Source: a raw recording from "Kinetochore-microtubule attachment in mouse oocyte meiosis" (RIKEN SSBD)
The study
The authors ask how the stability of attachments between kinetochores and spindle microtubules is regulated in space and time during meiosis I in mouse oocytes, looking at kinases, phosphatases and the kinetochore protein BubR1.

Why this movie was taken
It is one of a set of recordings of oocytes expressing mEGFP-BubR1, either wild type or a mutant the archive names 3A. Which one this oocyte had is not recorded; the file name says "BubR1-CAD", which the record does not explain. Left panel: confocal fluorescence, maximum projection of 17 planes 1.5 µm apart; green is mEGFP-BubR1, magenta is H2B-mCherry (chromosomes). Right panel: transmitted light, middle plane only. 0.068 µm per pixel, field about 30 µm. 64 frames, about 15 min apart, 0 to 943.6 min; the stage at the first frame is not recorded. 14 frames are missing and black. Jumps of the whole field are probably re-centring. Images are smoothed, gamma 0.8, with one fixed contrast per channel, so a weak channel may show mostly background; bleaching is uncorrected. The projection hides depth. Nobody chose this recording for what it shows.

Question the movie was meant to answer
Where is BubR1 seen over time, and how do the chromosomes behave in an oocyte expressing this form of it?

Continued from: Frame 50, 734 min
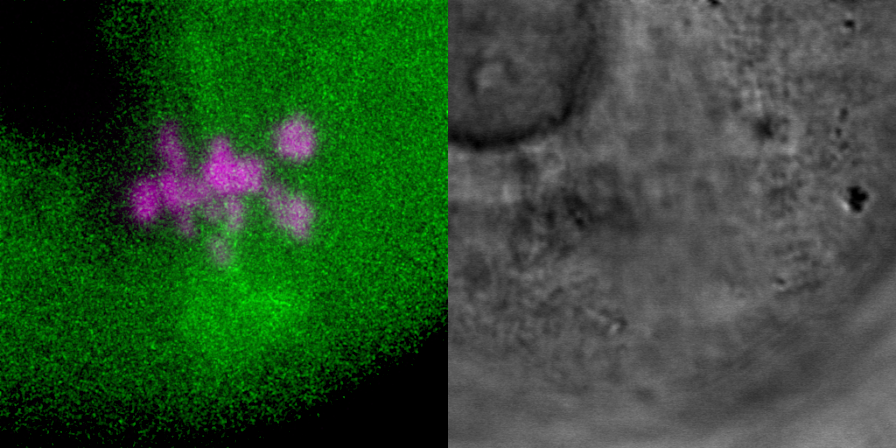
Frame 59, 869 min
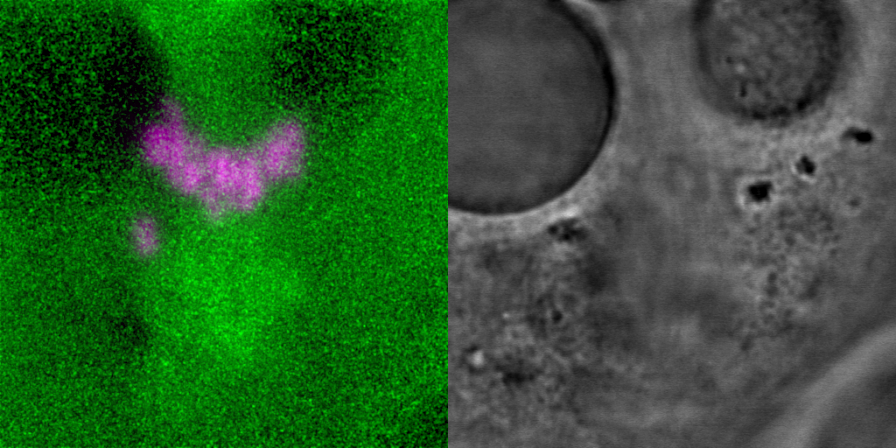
The oocyte has drawn its scattered meiosis II chromosomes into one nearly continuous band, its most plate-like arrangement since anaphase I. The separate clumps at 734 min had drawn closer by 779 min and joined by 809 min; by 869 min they form a bowed band about 11 µm long, convex toward the BubR1-rich mass. A small separate body lies off one end, so alignment is incomplete, and depth overlap could exaggerate the continuity.

The main diffuse BubR1 mass persists on the cortical side, while the faint inner streak has strengthened into a column beyond the chromosomes, between two BubR1-poor round bodies. By 794 min this column was brighter than open cytoplasm alongside, so it is more likely a weaker opposing half-spindle than cytoplasm squeezed between vacuoles, making monopolarity less certain. One end of the band abuts the larger body, which may be bending or displacing the spindle. The second body is probably another vacuole coming into focus.

No kinetochore foci are distinct, and chromosomes remain condensed without anaphase II, as expected without fertilization.

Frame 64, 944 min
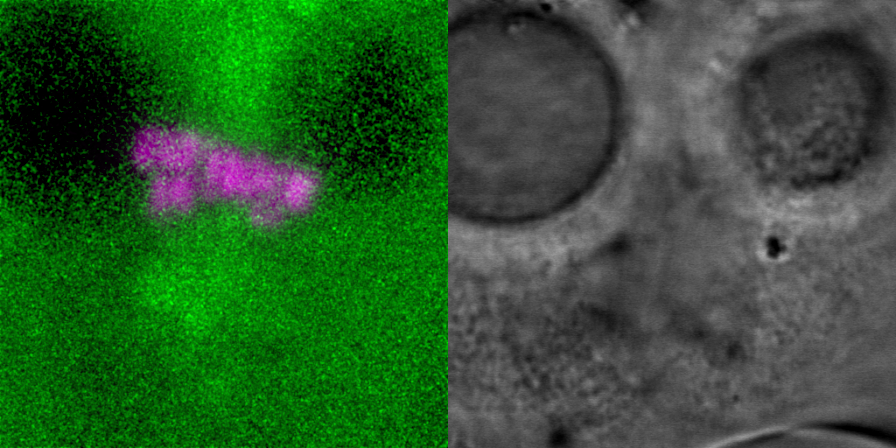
The oocyte has completed its slow congression: its meiosis II chromosomes now form a straight, metaphase-like plate about 13 µm long, without anaphase II. The stray body closed on the band by 884 min and had apparently joined its end by 899 min, while the bow flattened. The plate then swung by more than 20 degrees, reversing its tilt by 914 min and holding it. The spindle probably rotated between the flanking vacuoles, although chromosome shuffling could contribute. The plate's edges remain ragged, and one end is split into two clumps.

Diffuse mEGFP-BubR1 has strengthened on the inner side until it matches the cortical mass. Balanced pulling from two half-spindles would explain both this and the flattening, so a monopolar spindle now looks unlikely for this stage. However, the column shows no tapered pole, and tubulin is unlabelled.

BubR1 foci remain indistinct, as expected for mature attachments but also if the bright diffuse pool hides them. Alignment alone cannot show whether attachments are correct or identify the BubR1 form.

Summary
In meiosis I, a mouse oocyte must attach homologous kinetochores to opposite spindle poles. BubR1 supports the checkpoint and stable attachments; its kinetochore pool can recruit PP2A-B56, but in mouse oocytes BubR1 kept off kinetochores still did both jobs [PMC7072534]. This oocyte began with an intact nucleus (0 min), which had broken down by 30 min. By 60 min, mEGFP-BubR1 marked kinetochores strongly, while a diffuse pool filled what was probably the microtubule mass. Bivalents spread over this mass (90–120 min), formed a probable belt (180 min), then converged on the equator of an apparently bipolar spindle (255 min). Congression stayed incomplete at 300 min. Homologues had probably begun separating by 330 min, and a large presumed polar body was seen at 359–389 min.

From 404 min, tracking most likely followed the oocyte's own set. Its chromosomes stayed largely condensed, scattered between two BubR1 regions (about 494–569 min), regathered on one side of a lopsided spindle by 614 min, and slowly formed a ragged metaphase-like plate as a second BubR1 column grew opposite the first (869–944 min). Anaphase II did not occur, as expected in unfertilized oocytes.

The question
The movie answers partly. BubR1 formed no foci at 0 min, began loading by 30 min and was strong on kinetochores from 60 to 135 min. The brightest foci then lost about 40% of their contrast by 300 min and were near the grain at 330 min. The diffuse pool brightened by about a third meanwhile, so bleaching alone does not explain the loss. BubR1 probably left maturing attachments, and the bright pool hid what remained. In a sister recording that showed no anaphase I, foci were still clear at 450 min; in another they weakened by 345 min and were lost by 405 min, across anaphase I. A diffuse pool persisted around the probable spindle in both divisions. Foci were indistinct in meiosis II, although one sister oocyte showed them during prometaphase II.

Chromosomes congressed incompletely before anaphase I (255–300 min), separated loosely (330 min), and in meiosis II scattered (569 min) before aligning (944 min). Attachments and segregation accuracy cannot be judged without tubulin or chromosome counts. The forms of this oocyte and its sisters are unrecorded, so they cannot show what wild-type or 3A BubR1 does.

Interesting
1. Anaphase I began roughly 4.5–5.5 h after nuclear breakdown without a tight plate; in one study control oocytes took about 8 h to extrude the polar body [PMC6416240]. A few misaligned bivalents do not always stop mouse oocytes, so the checkpoint may have been weak, or satisfied by incorrect attachments. I am confident about the timing, much less about the cause. Test: compare both BubR1 forms with uninjected oocytes, using securin-reporter destruction, Mad2, cold-stable microtubules and a low nocodazole dose.

2. Congression in meiosis II took about seven hours from the loosening of the cluster, against about 70 min in other mouse oocytes, where chromosomes also make excursions of up to 15 µm [PMC6680117]. Scattering itself may thus be an exaggerated normal phase; the delay is the unusual part. A lopsided spindle, unstable attachments, imaging stress or the flanking round bodies could cause it. Similar bodies appear in the sister oocytes, two of which gathered their meiosis II chromosomes much sooner, so their presence alone is not enough. Test: image tubulin and a pole marker, vary the light dose, and count kinetochores in chromosome spreads.

3. The presumed polar body was large, about 30 by 20 µm. No cell edge lay near the separating chromosomes at 330 min, so anaphase may have started before the spindle reached the cortex. In other work, polar bodies were enlarged when spindle migration after anaphase onset failed, and in 14% of mock-depleted oocytes [PMC6168559]. I am moderately sure of the size, though its shape is flattened. Test: measure whole-cell volumes and spindle position at anaphase, and delay anaphase briefly with a reversible APC/C or proteasome inhibitor.

